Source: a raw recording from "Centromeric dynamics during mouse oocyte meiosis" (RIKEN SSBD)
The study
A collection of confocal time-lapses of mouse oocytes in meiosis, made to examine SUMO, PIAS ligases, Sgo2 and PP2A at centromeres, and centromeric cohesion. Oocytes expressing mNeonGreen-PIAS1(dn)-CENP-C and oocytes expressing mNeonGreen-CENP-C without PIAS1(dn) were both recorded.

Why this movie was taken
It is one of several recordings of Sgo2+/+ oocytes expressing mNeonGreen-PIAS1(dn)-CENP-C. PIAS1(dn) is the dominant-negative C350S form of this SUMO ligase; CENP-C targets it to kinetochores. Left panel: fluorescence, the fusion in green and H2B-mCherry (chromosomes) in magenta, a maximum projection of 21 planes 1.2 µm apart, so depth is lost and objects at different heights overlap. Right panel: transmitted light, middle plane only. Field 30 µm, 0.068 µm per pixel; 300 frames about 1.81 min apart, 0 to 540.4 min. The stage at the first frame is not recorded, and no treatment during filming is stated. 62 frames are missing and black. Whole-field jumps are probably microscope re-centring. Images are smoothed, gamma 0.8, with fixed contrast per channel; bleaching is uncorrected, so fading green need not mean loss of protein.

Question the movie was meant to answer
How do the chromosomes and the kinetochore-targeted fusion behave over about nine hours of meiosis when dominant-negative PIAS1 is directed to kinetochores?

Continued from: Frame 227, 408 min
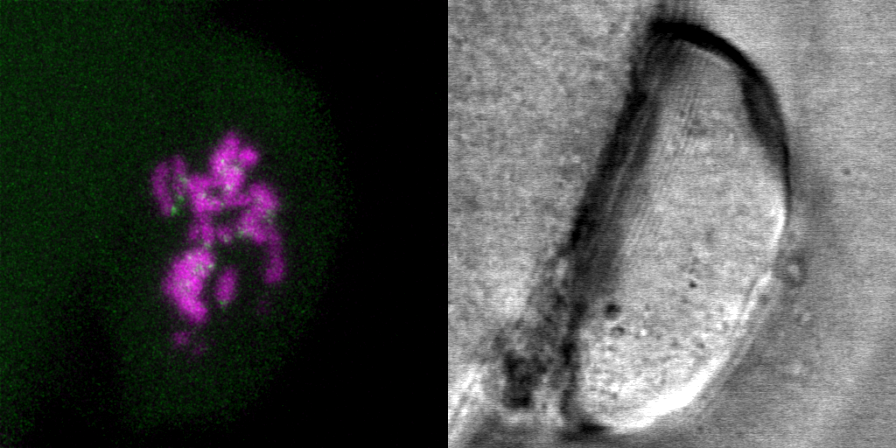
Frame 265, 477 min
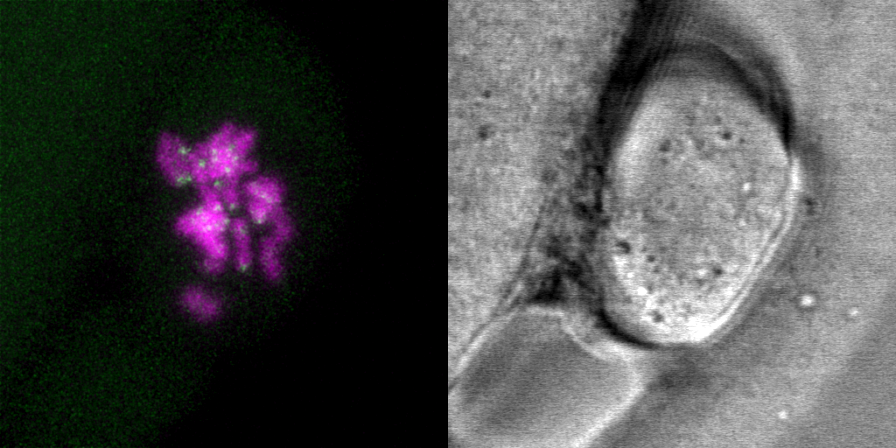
The polar body rounds up while its chromosomes hold their neighbours, still condensed and without a nucleus. It shortens from about 27 to 20 µm in the imaged plane, mostly by 454 min, while staying about 12 µm wide. Its whole projected cytoplasm shortens less, to about 23 µm, so part of the change is one end leaving the middle plane. The main chromosome set shortens only from about 13 to 10–11 µm, consistent with passive crowding in a shorter cell.

A smooth, granule-poor bulge also appears between the oocyte and the polar body's shrinking end and enlarges. It carries diffuse fusion signal as bright as the polar body and dimmer than the oocyte, whereas the surrounding fluid is dark, so it is cytoplasm. It may be a bleb or fragment shed by the polar body, which would help explain the shortening, though no connection is visible.

The two arms on the oocyte-facing side lose the gap between them, and foci 1.5–2 µm apart lie on or beside them. Tilting or overlap would explain this, and their relation can no longer be read. Fusion foci remain distinct, so the dimming at 408 min does not imply that the fusion has left the kinetochores. The oocyte's own chromatin touches the field edge only at 417–421 min.

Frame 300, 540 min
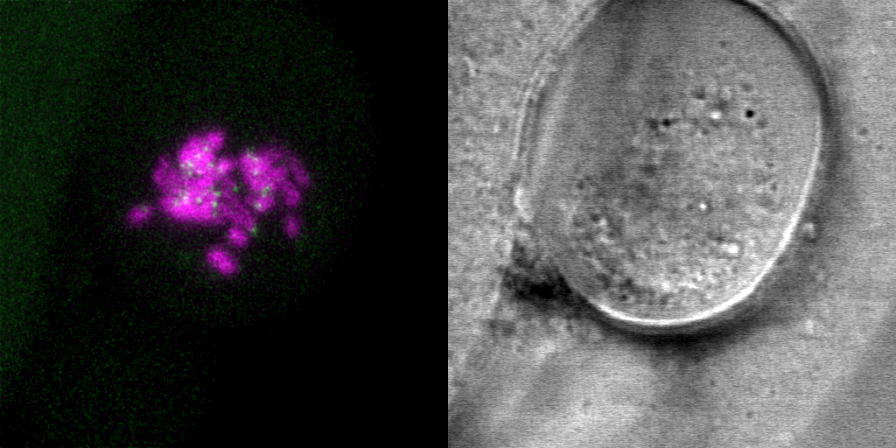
The polar body and its chromosomes stay nearly static until about 537 min, then change shape abruptly within the last two recorded minutes. Between 539 and 540 min the polar body widens from about 13 to 20 µm, is at least 22 µm long, and has a smooth margin; granules keep to one side, leaving clear cytoplasm toward the oocyte and at one end. Its projected cytoplasm widens too, so this is more than a change of focus. The diffuse fusion signal falls only slightly, however, where a large uptake of water should dilute it more. Rolling or flattening is therefore likelier than osmotic swelling, and would also explain the new view of the chromosomes; a single frame cannot settle this.

The chromosomes, fixed among their neighbours for an hour, now appear as two main clusters with small bodies at their margins. They remain condensed, without a nucleus, and fusion foci persist on them. The granule-poor bulge is no longer distinct in transmitted light, but faint cytoplasmic signal remains in its place, so it has not clearly been resorbed.

The recording therefore shows that homologues largely separate and a polar body forms despite PIAS1(dn) at kinetochores. Sister cohesion, the outlier's fate and meiosis II in the oocyte remain unresolved, and this oocyte alone cannot reveal a PIAS1(dn) effect.

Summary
In meiosis I, microtubules pull homologous kinetochores toward opposite poles while crossovers and arm cohesion hold bivalents together, until separase cuts arm cohesin. Here the oocyte begins with scattered, condensed bivalents, probably in early prometaphase I, with PIAS1(dn)-CENP-C concentrated in kinetochore foci. One outlying bivalent is drawn into the group at 65–69 min; a second appears on the other side at 80 min and never joins. By 63–132 min the bivalents orient along a shared axis, as on a bipolar spindle, but do not form a plate. They partly congress by 177 min, appear looser at 195 min and form their tightest band by 213–215 min. Anaphase I starts at about 248–249 min: two chromosome sets lead with their kinetochores and trail long arms. A large polar body has formed by 258 min with arms still bridging the cleft, which is clear by 262 min; stragglers join the polar-body set by about 295 min. The polar-body chromosomes then spread (311–336 min), reshuffle and settle from 385 min, condensed and without a visible nucleus. A cytoplasmic bulge grows beside the polar body after about 437 min. In the final two minutes the polar body changes shape and its chromosomes appear rearranged, probably by rolling or flattening. The oocyte's own chromatin is almost entirely out of view after 266 min.

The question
The movie answers the question partly. The fusion marks kinetochores from prometaphase (0–132 min) through anaphase (249–253 min), and foci remain on polar-body chromosomes at 540 min. Bivalents orient but align incompletely (132–248 min), then most homologues separate and a polar body forms (249–262 min), so PIAS1(dn) does not block these steps in this oocyte. Arms separate at anaphase; whether centromeric cohesion survives is unclear, because foci are crowded and the paired arms seen at 385–408 min carry separate foci. Oocyte meiosis II and the outlier's fate are not shown. Slow alignment cannot be attributed to PIAS1(dn): the long CENP-C recording also keeps some bivalents outside its band past two hours, and it does not reach anaphase in 437 min, so it cannot serve as a control for segregation or cohesion. In two other PIAS1(dn) oocytes chromosomes scatter as separate small bodies after anaphase I, while a third shows no anaphase in about 520 min, so outcomes vary.

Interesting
1. Anaphase begins although one bivalent is still uncongressed at 249 min; it is then left behind the oocyte's set. Mouse oocytes respond weakly to a few misaligned chromosomes (PMC3898714), so a weak checkpoint signal is plausible. If filming began soon after nuclear envelope breakdown, anaphase at about four hours may also be early. I am sure of the outlier, less of its attachment and the timing. Imaging Mad2, stable microtubules and envelope breakdown in both genotypes would test this.

2. A thin straggling arm with one visible focus (266–284 min), an arm with a single terminal focus (385–408 min) and small bodies in the polar body (331 and 540 min) could be lone chromatids from premature sister separation, or dyads seen edge-on. At 372–383 min the oocyte's chromatin also lies in at least two places. Confidence is low. Chromosome spreads of the egg and polar body, with kinetochore and Rec8 staining, would distinguish them.

3. Polar-body chromosomes rearrange after telophase, first into a ring and chain, without forming a nucleus. A residual or new spindle, or cortical flow, could move them. The rearrangement is clear, its cause is not. Tubulin labelling with nocodazole or actin inhibitors would separate these, and volume imaging would test whether the final change is rolling or swelling.

